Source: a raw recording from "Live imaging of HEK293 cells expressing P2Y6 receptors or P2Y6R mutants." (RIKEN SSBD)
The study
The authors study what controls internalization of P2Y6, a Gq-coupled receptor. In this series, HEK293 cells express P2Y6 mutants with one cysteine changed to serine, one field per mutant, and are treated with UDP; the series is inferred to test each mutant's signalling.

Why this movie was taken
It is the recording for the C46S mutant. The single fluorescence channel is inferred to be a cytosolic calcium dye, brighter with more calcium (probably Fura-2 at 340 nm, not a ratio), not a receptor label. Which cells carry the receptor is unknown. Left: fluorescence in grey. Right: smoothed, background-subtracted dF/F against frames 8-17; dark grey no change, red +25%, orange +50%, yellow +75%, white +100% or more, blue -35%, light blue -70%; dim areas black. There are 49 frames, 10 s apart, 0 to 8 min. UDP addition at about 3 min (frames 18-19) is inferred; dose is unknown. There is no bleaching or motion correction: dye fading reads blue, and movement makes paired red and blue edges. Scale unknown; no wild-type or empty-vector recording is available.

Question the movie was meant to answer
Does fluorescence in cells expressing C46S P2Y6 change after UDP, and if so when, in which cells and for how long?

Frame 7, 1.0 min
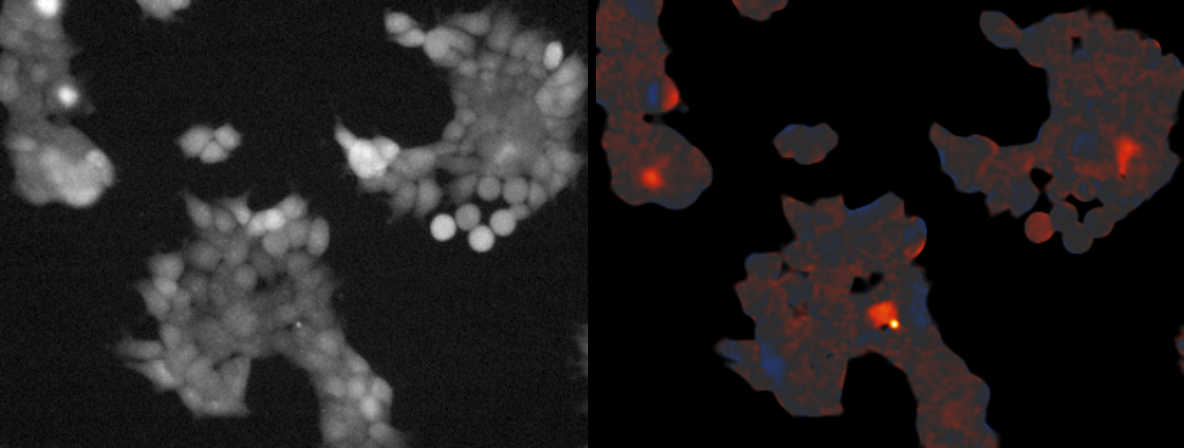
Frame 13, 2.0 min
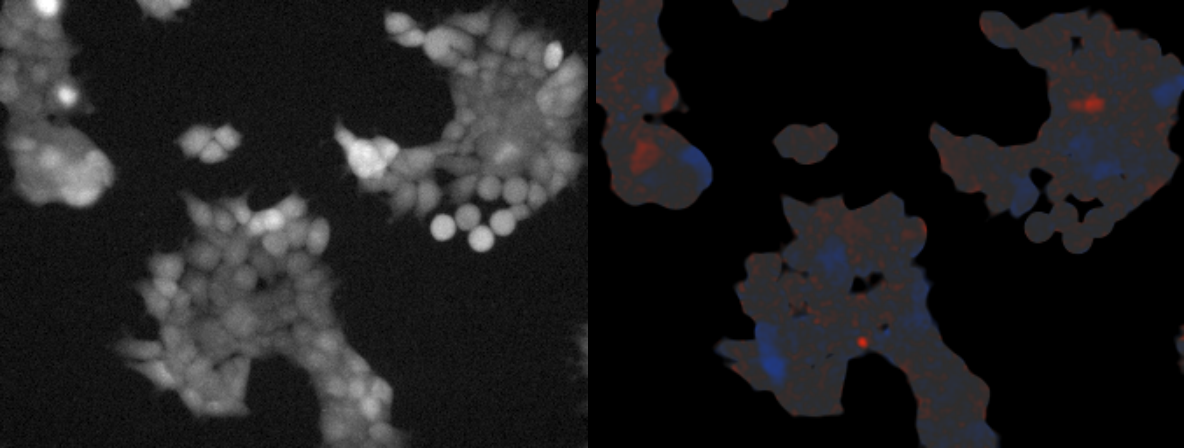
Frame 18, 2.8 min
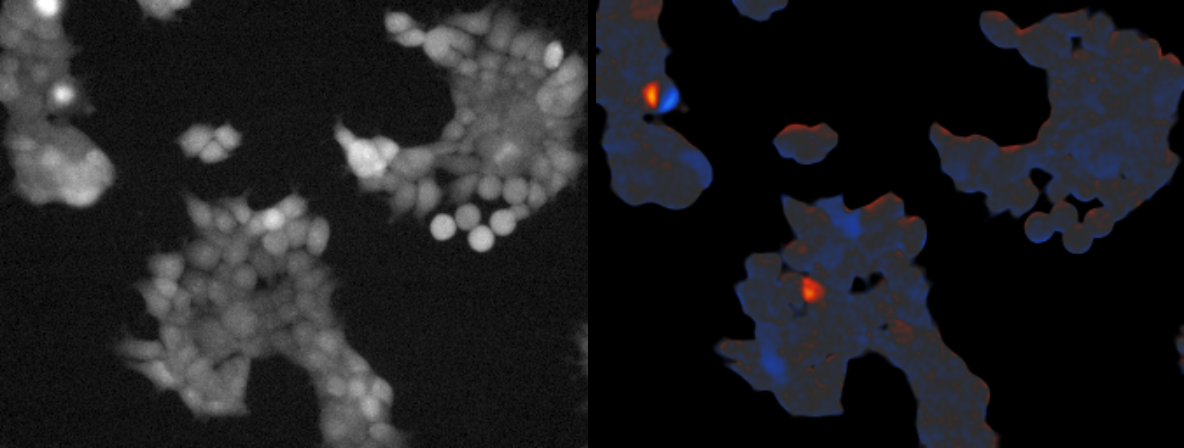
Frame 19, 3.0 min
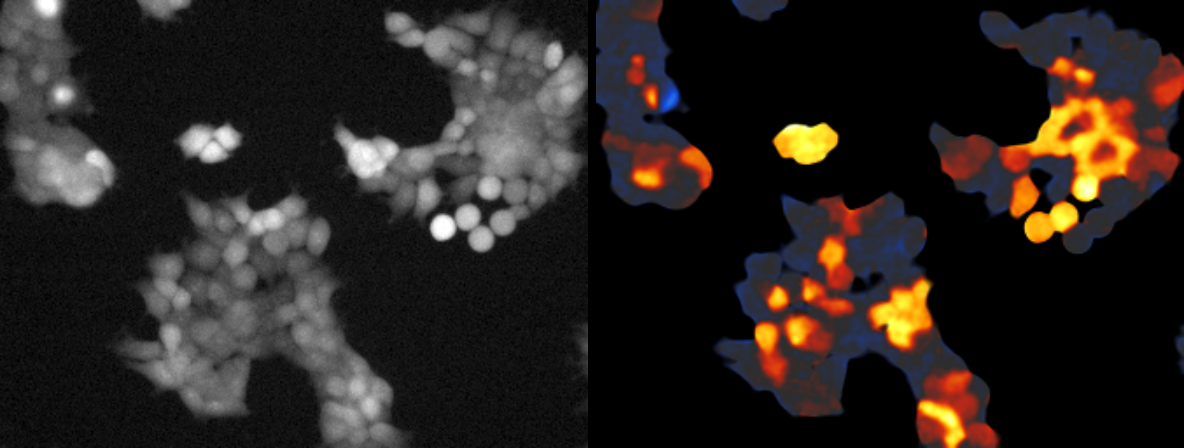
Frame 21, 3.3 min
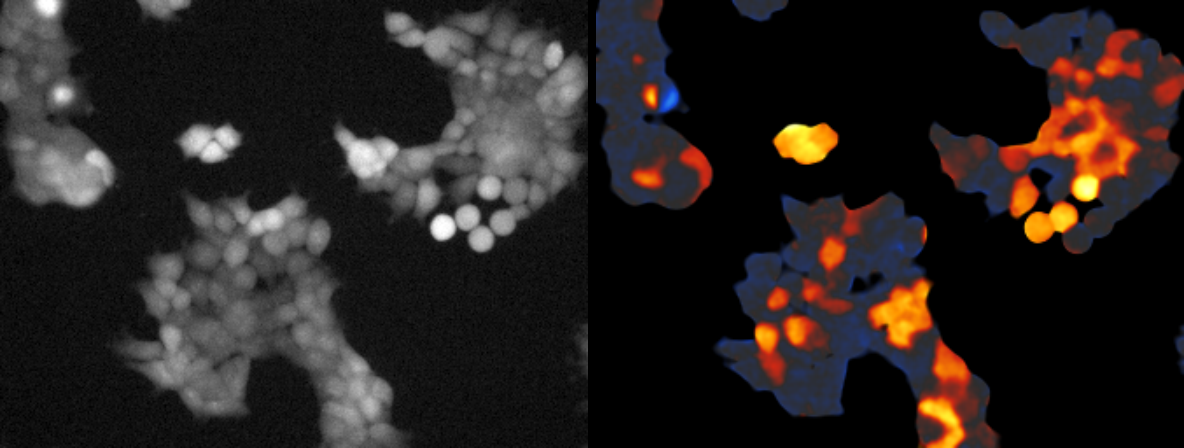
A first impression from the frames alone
Cells that fire spontaneously are almost all UDP responders. Seen and measured in the notes: about 92% of the area that spiked before UDP rises at 3.0 min, against 29% elsewhere. This field also spiked more than the four sister mutant fields. Established: ligand-independent oscillation has been reported for P2Y6 in HeLa cells on soft silicone but not glass [PMC11817550]. Inference: C46S, or high receptor expression, may give basal Gq signalling or sensitivity to released nucleotide. Larger stores or more excitable IP3 receptors would give the same overlap.

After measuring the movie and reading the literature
Most cells that spike unprompted also answer UDP
In one field of human cells given a mutant UDP receptor, the 10 of 89 cell regions that clearly flashed on their own before UDP all brightened when UDP arrived, against 33 of the 79 quiet ones; at looser or stricter cut-offs a few flashing regions did not.

The deciding controls (vector, wild type, receptor label, inhibitors, an unrelated agonist) do not exist here, so the cause is untested. The overlap itself is real in this one field.

Before UDP, 10 of 89 cell regions flicker; some fire once, one fires every 20-30 s for about two minutes. At the inferred UDP addition all 10 brighten, against 33 of 79 quiet regions (p=0.0004; within-island shuffle p=0.001). By area it is 90% against 28%, as the first reader found. The count depends on cut-offs: a weaker spike threshold adds one non-responder (12/13), and requiring a rise above 20% gives 8/10. By site it is 11/11, or 11/12 at a lower threshold.

Could processing have made it? The file is a single-plane 8-bit, gamma-adjusted, enlarged export; no projection is recorded. Baselines were recomputed from grey frames. Gamma inversion is approximate, so amplitudes are too, but it acts alike on spikers and others. Injected spikes were found equally in both classes. Removing the drifting particle leaves 10/10, and the rise is centred on the spike footprint rather than spilling from neighbours. Ten-second sampling hides faster spikes, and automatic regions sometimes merge cells.

After UDP the flicker stops: the same detector finds it in 9 of 10 spikers before and 0 of 10 after. It recovers 97% of injected 15% spikes but only 21% of 10% ones, so small ripples could persist.

Sisters are weak support: C148S 3/3 and C220S 1/1 respond, C52S 0/1 (probably movement), pooled p=0.054. C46S has more spikers per responder (10/43 against 4/96), but one field per mutant cannot blame the mutation.

The leading reading is that spikers come from cells bearing working P2Y6 with some pre-UDP tone. Against a simple dose effect, spikers do not respond significantly more (p=0.27), and 7 of the 9 strongest responders were quiet. General excitability predicts the same overlap; spike and response sizes correlate (r=0.74, p=0.015), which fits either reading. Trace nucleotide is open: synchrony (p=0.17) and early excess (p=0.09) are not significant.

The nearest paper opened, PMC11817550, already reports P2Y6-dependent spontaneous oscillation in HeLa on soft silicone, not on glass, with oscillating cells answering agonist. What remains is the per-region overlap in HEK293 and the stop after UDP. The source paper could not be read.

Verdict: a real overlap, a new case of a known kind, mechanism undetermined.

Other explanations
1. General excitability (fuller stores, more sensitive IP3 receptors) independent of P2Y6; about 35%. For: predicts the same overlap; spike and response amplitudes correlate across the 10 spikers (r=0.74, p=0.015), though coarse regions dilute both alike; store content is tied to oscillation in HeLa, and density changes the pattern in HEK293 too (PMC4580325). Against: nothing here excludes it. Needs an unrelated agonist.
2. Released or contaminating nucleotide on P2Y6 (a form of the leading reading), or on native P2Y receptors such as P2Y1 (PMC12222587). For: more active region-frames in the first nine than the last nine frames (16 vs 7), but a binomial test gives p=0.09 and repeats are not independent. Against: synchrony not significant (p=0.17), which does not exclude steady nucleotide; in HeLa an antagonist did not stop P2Y6 oscillation.
3. C46S itself raises basal activity; about 10%, within the leading reading. For: 10/43 vs 4/96. Against: one field each; C148S and C220S also have spikers.
4. Artefact producing the overlap; about 3%. See full report.

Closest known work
NEAREST: PMC11817550 (opened; by Nishimura, Nishida and colleagues). P2Y6-transfected HeLa on soft silicone oscillate without ligand in about 30% of cells; absent with control plasmid or on glass; needs G-protein coupling and the RGD motif; persists with MRS2578. Agonist raises calcium in oscillating and non-oscillating cells. Same: receptor, spontaneous activity in a subset, oscillating cells answer agonist. Differs: HeLa, soft silicone. LEFT AS NEW: a per-region count of the overlap in HEK293 with a cysteine mutant, with non-responders as internal comparison, and loss of spiking after UDP; not found in the passages read.
PMC4580325 (opened): density and store content affect agonist-evoked oscillation; not spontaneous.
PMC4836367 (opened in passages): endothelial cells differ in agonist sensitivity and show rare spontaneous transients (0.97%); no such overlap in those passages.
PMC12222587 (opened in passages): native P2Y1 in HEK293.
PMC9890698 and PMC7774774: abstract openings only; constitutive P2Y1 signalling; spontaneous spiking in pituitary cells.

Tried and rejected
Colour-panel effect: grey panel gives the same overlap. Movement: one C46S event removed; C52S frame-18 events and the C119S edge event treated as movement. Uneven detectability: injection equal. Island clustering: within-island nulls. Drifting particle: overlap holds without it. Blur from responding neighbours: response centred on the footprint at 11/11 sites. UDP arriving in frame 18: frames 1 and 18 left out. Ideas not supported: spikers respond more strongly (p=0.27), field-wide synchrony (p=0.17), decline of spiking before UDP (p=0.09), spiking continuing after UDP (0/10).

